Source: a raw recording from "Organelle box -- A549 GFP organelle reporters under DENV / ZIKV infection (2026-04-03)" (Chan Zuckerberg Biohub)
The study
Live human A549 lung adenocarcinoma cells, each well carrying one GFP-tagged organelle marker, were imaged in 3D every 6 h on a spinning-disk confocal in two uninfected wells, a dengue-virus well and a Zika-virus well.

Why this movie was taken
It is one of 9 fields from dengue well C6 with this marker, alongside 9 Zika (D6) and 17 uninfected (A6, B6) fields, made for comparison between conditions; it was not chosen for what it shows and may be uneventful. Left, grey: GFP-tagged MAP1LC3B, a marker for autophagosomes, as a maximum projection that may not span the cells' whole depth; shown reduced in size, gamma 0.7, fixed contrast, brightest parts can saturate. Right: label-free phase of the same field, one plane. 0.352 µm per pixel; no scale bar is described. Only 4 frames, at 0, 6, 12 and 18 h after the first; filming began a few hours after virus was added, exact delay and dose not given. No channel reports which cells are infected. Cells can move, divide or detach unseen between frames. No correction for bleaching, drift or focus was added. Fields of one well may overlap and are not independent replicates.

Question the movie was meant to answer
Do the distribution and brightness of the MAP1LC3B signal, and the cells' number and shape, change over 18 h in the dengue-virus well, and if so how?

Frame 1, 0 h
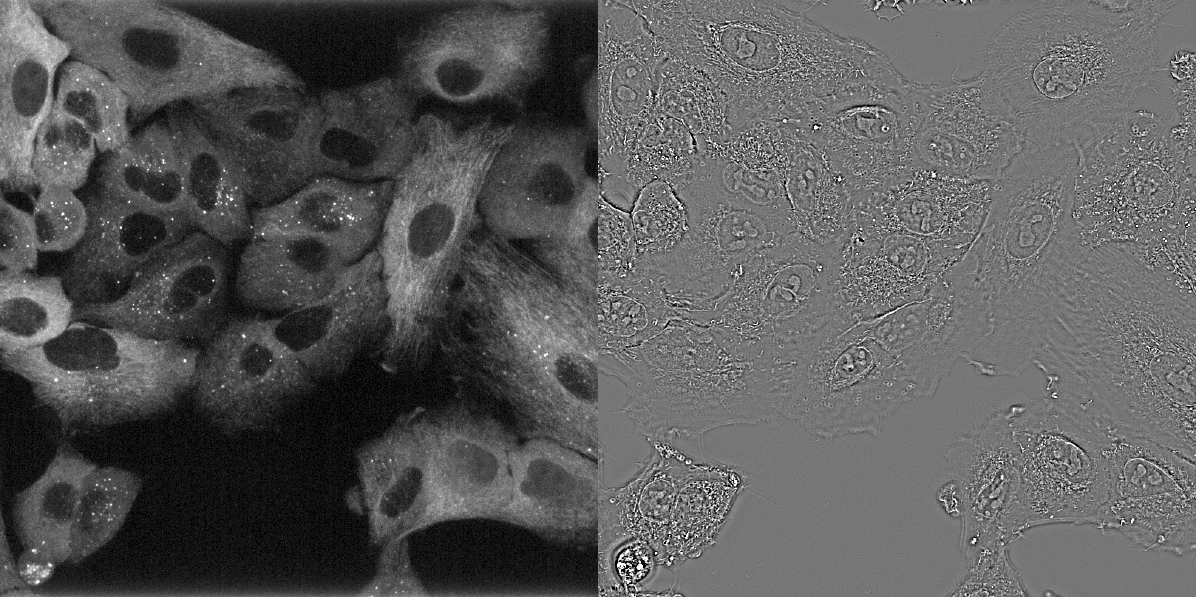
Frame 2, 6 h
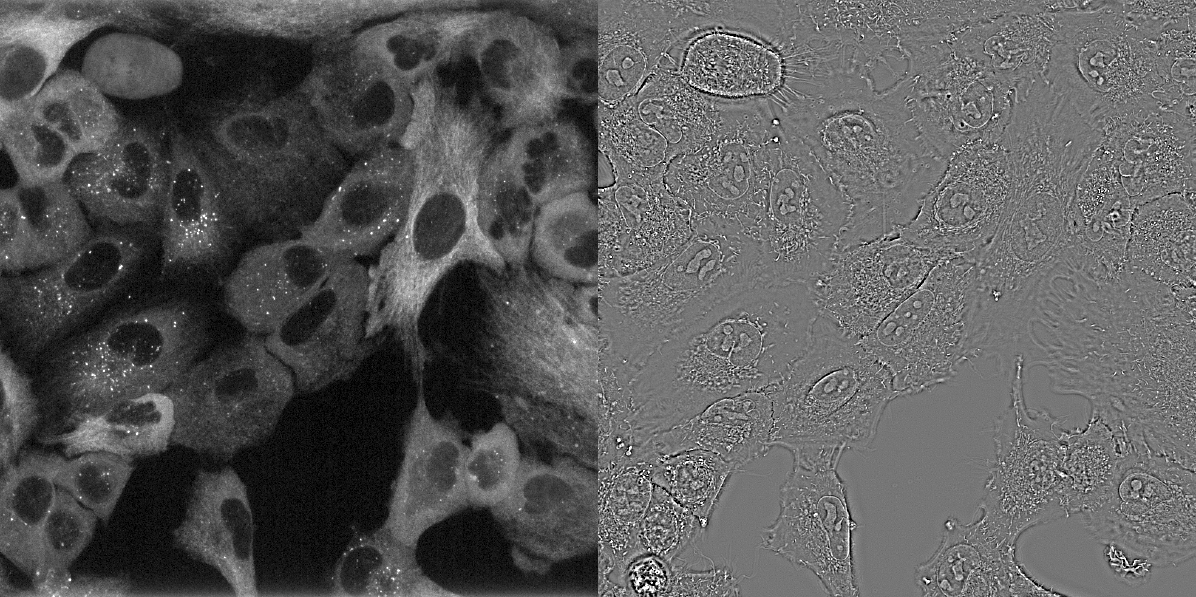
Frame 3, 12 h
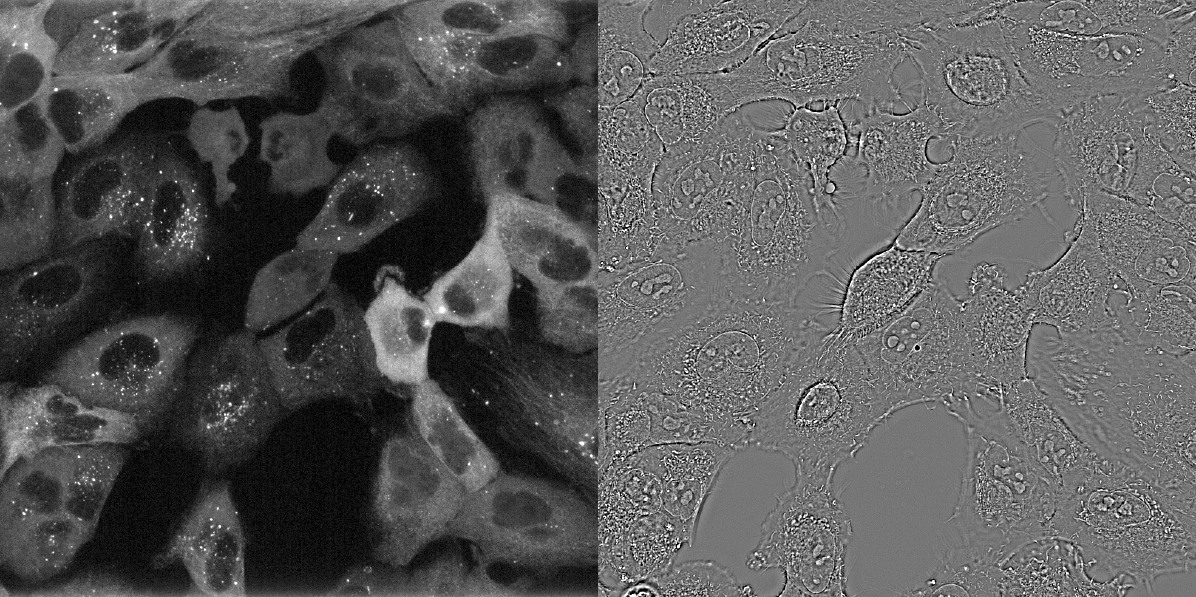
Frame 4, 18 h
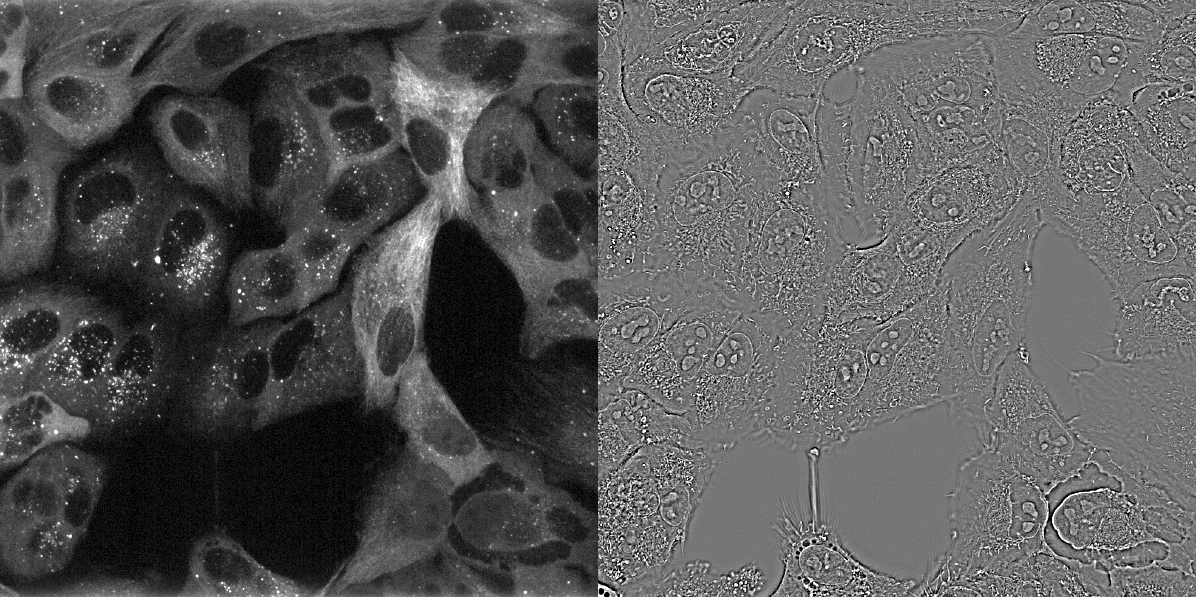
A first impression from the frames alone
Delayed rise in LC3B puncta, level to 6 h and then about doubled by 18 h, carried by a subset of cells. Seen and measured in the earlier notes: bright puncta per cell area stay flat from 0 to 6 h, then rise about 1.4-fold and 1.5-fold, to 2.1-fold over 18 h. Typical diffuse signal falls only about 12%. A second dengue field rises about 1.8-fold, against 0.7- to 1.3-fold in four uninfected fields. Inference: a lag followed by a rise fits a response to viral replication better than immediate stress from adding virus. More autophagosome formation, slower lysosomal clearance, or rising cell density in this field could also produce it. One uninfected field reaches 1.8-fold at a stricter brightness threshold, so the contrast is not secure.

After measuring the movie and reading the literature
LC3 spots roughly double in a dengue well
In all three fields checked from one dengue-treated well of lung cells, spots of an autophagy marker roughly doubled per cell area over 18 hours and ended well above two uninfected fields and one Zika field, but one uninfected field doubled too from a low start, so the virus is a likely, not proven, cause.

The tests that would tie this to virus could not be run: no channel shows which cells are infected, there is one dengue well, and there is no flux control. LC3B puncta reflect both formation and clearance of autophagosomes, so mechanism is untested.

The rise itself is seen. Puncta in the main field went 11.3, 12.8, 18.0, 25.1 per 1000 µm² of cell, 1.8- to 3.1-fold depending on threshold. It survives absolute thresholds and matching on diffuse signal (13.8 to 29.2), and it is plain by eye. Steady spot width and near-steady recovery of synthetic spots (0.86 to 0.91) argue against focus or bleaching. A maximum projection can add spots when cells thicken; thickness was not measured. By-eye nuclei rose from about 29 to 39, so the gain per nucleus is about 1.7-fold, not 2.2.

In 3 of 3 dengue fields, density rose about 2.2-fold to 22-25. In 0 of 3 other fields did it pass 15. But fold change does not separate the groups: one of two uninfected fields also rose 2.2-fold, from 5.2 to 11.4, and the Zika field 1.5-fold. What separates them is the final level and the absolute gain, +12 to +14 against +3 to +6. I chose those measures after seeing the data, and fields of one well are not replicates.

Two further parts of the claim narrow. The lag is not general: level to 6 h in two of three dengue fields, absent in the third. Two cells followed by eye in the main field already gained spots by 6 h. "Carried by a subset" is half right: the densest fifth of tiles supplies about half the gain, yet the rest also more than doubled (7.3 to 16.6), so the unevenness was there at the start and did not grow.

Best reading, about 55%: a dengue-associated accumulation of LC3B structures. A difference of this well unrelated to infection is the main rival (25%). Crowding is next (12%): the main field gained about a third more nuclei, although an uninfected field that filled from 69 to 90% changed only 1.25-fold. The inconsistent lag, and the unknown time of virus addition, give no support for viral replication as the trigger.

The source record reports no result. Increased LC3 puncta after dengue are already published for A549 at 36 h and with GFP-LC3 in HeLa at 24 h, where Zika does it too. Only a four-frame live time course is added. All 35 fields, replicate wells, viral antigen staining and a flux control would settle it.

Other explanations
1) Difference of this well unrelated to infection (medium, inoculum, evaporation, reporter variation), about 25%. Needs replicate dengue wells; not run. For: all three dengue fields share a well, and U2_1 shows puncta can double without virus. Against: the other three wells do not reach this level.
2) Crowding or depletion as cells multiply, about 12%. For: about 29 to 39 nuclei by eye in main at coverage of 79-82%, so coverage alone understates crowding; dengue fields D3 and D8 also fill in. Against: per-nucleus rise still about 1.7-fold in main; U1_3 goes 69 to 90% coverage with a 1.25-fold rise and ends at 14.9, against 24.2 in D8 at 92%. Nuclei were not counted in other fields.
3) Imaging or projection, about 5%. A maximum projection stacks spots from more depth when cells are thicker, raising spots per area. Against: per-nucleus count also rises, diffuse signal falls, spot width is steady. Thickness was not measured.
4) Cells moving in or out as sole cause, about 3%: the three fields agree and two re-identified cells gained spots.
5) Immediate stress from adding virus: not testable, as filming began hours later.

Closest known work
Nearest: PMC8540618 (opened, passages). DENV2 in A549 at MOI 10, 36 h: LC3-II raised against mock and heat-inactivated virus, LC3 puncta increased. Same cell line and direction; fixed, antibody-stained, one late time, infection stained.
PMC6334974 (opened, passages). GFP-LC3 in HeLa, 24 h: DENV and ZIKV both led to GFP-LC3 puncta, counted per cell, also without ATG5. Similar reporter and time; fixed HeLa.
PMC6801812 (opened, passages). GFP-LC3-Huh7.5: more puncta-positive cells at 15-60 min after DENV, before the window here.
PMC9294600 (opened, passages): perinuclear LC3 after DENV, partly citing others.
PMC10611120 (opened, passages): GFP-LC3 knock-in cells with DENV, drug study.
PMC3848819, PMC3185800: search abstracts only, not opened.
Left as new: only a coarse live time course, 4 frames, in A549, without infection status.

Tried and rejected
Automatic nuclear segmentation picked up gaps and background edges (59-94 objects), so its per-cell counts are not used; main-field nuclei were counted by eye instead (approximate, about ±3, lobed nuclei ambiguous). A check returned nothing and was rerun as a check. Absolute threshold >0.03 shows no change in main (87 to 83) but mostly counts texture and cannot detect the visible rise. Fold change alone was dropped as evidence of a viral effect because U2_1 matches it; end level and absolute gain are used, a choice made after seeing the data. Two folders already in the sandbox (other8, other10), probably U1_5 and U2_5 by list order, were not opened by me and view_frames did not show other10; not counted. They read 13.2 to 13.8 and 10.4 to 12.8. Phase texture rises in dengue and Zika fields but depends on plane and crowding; not pursued.

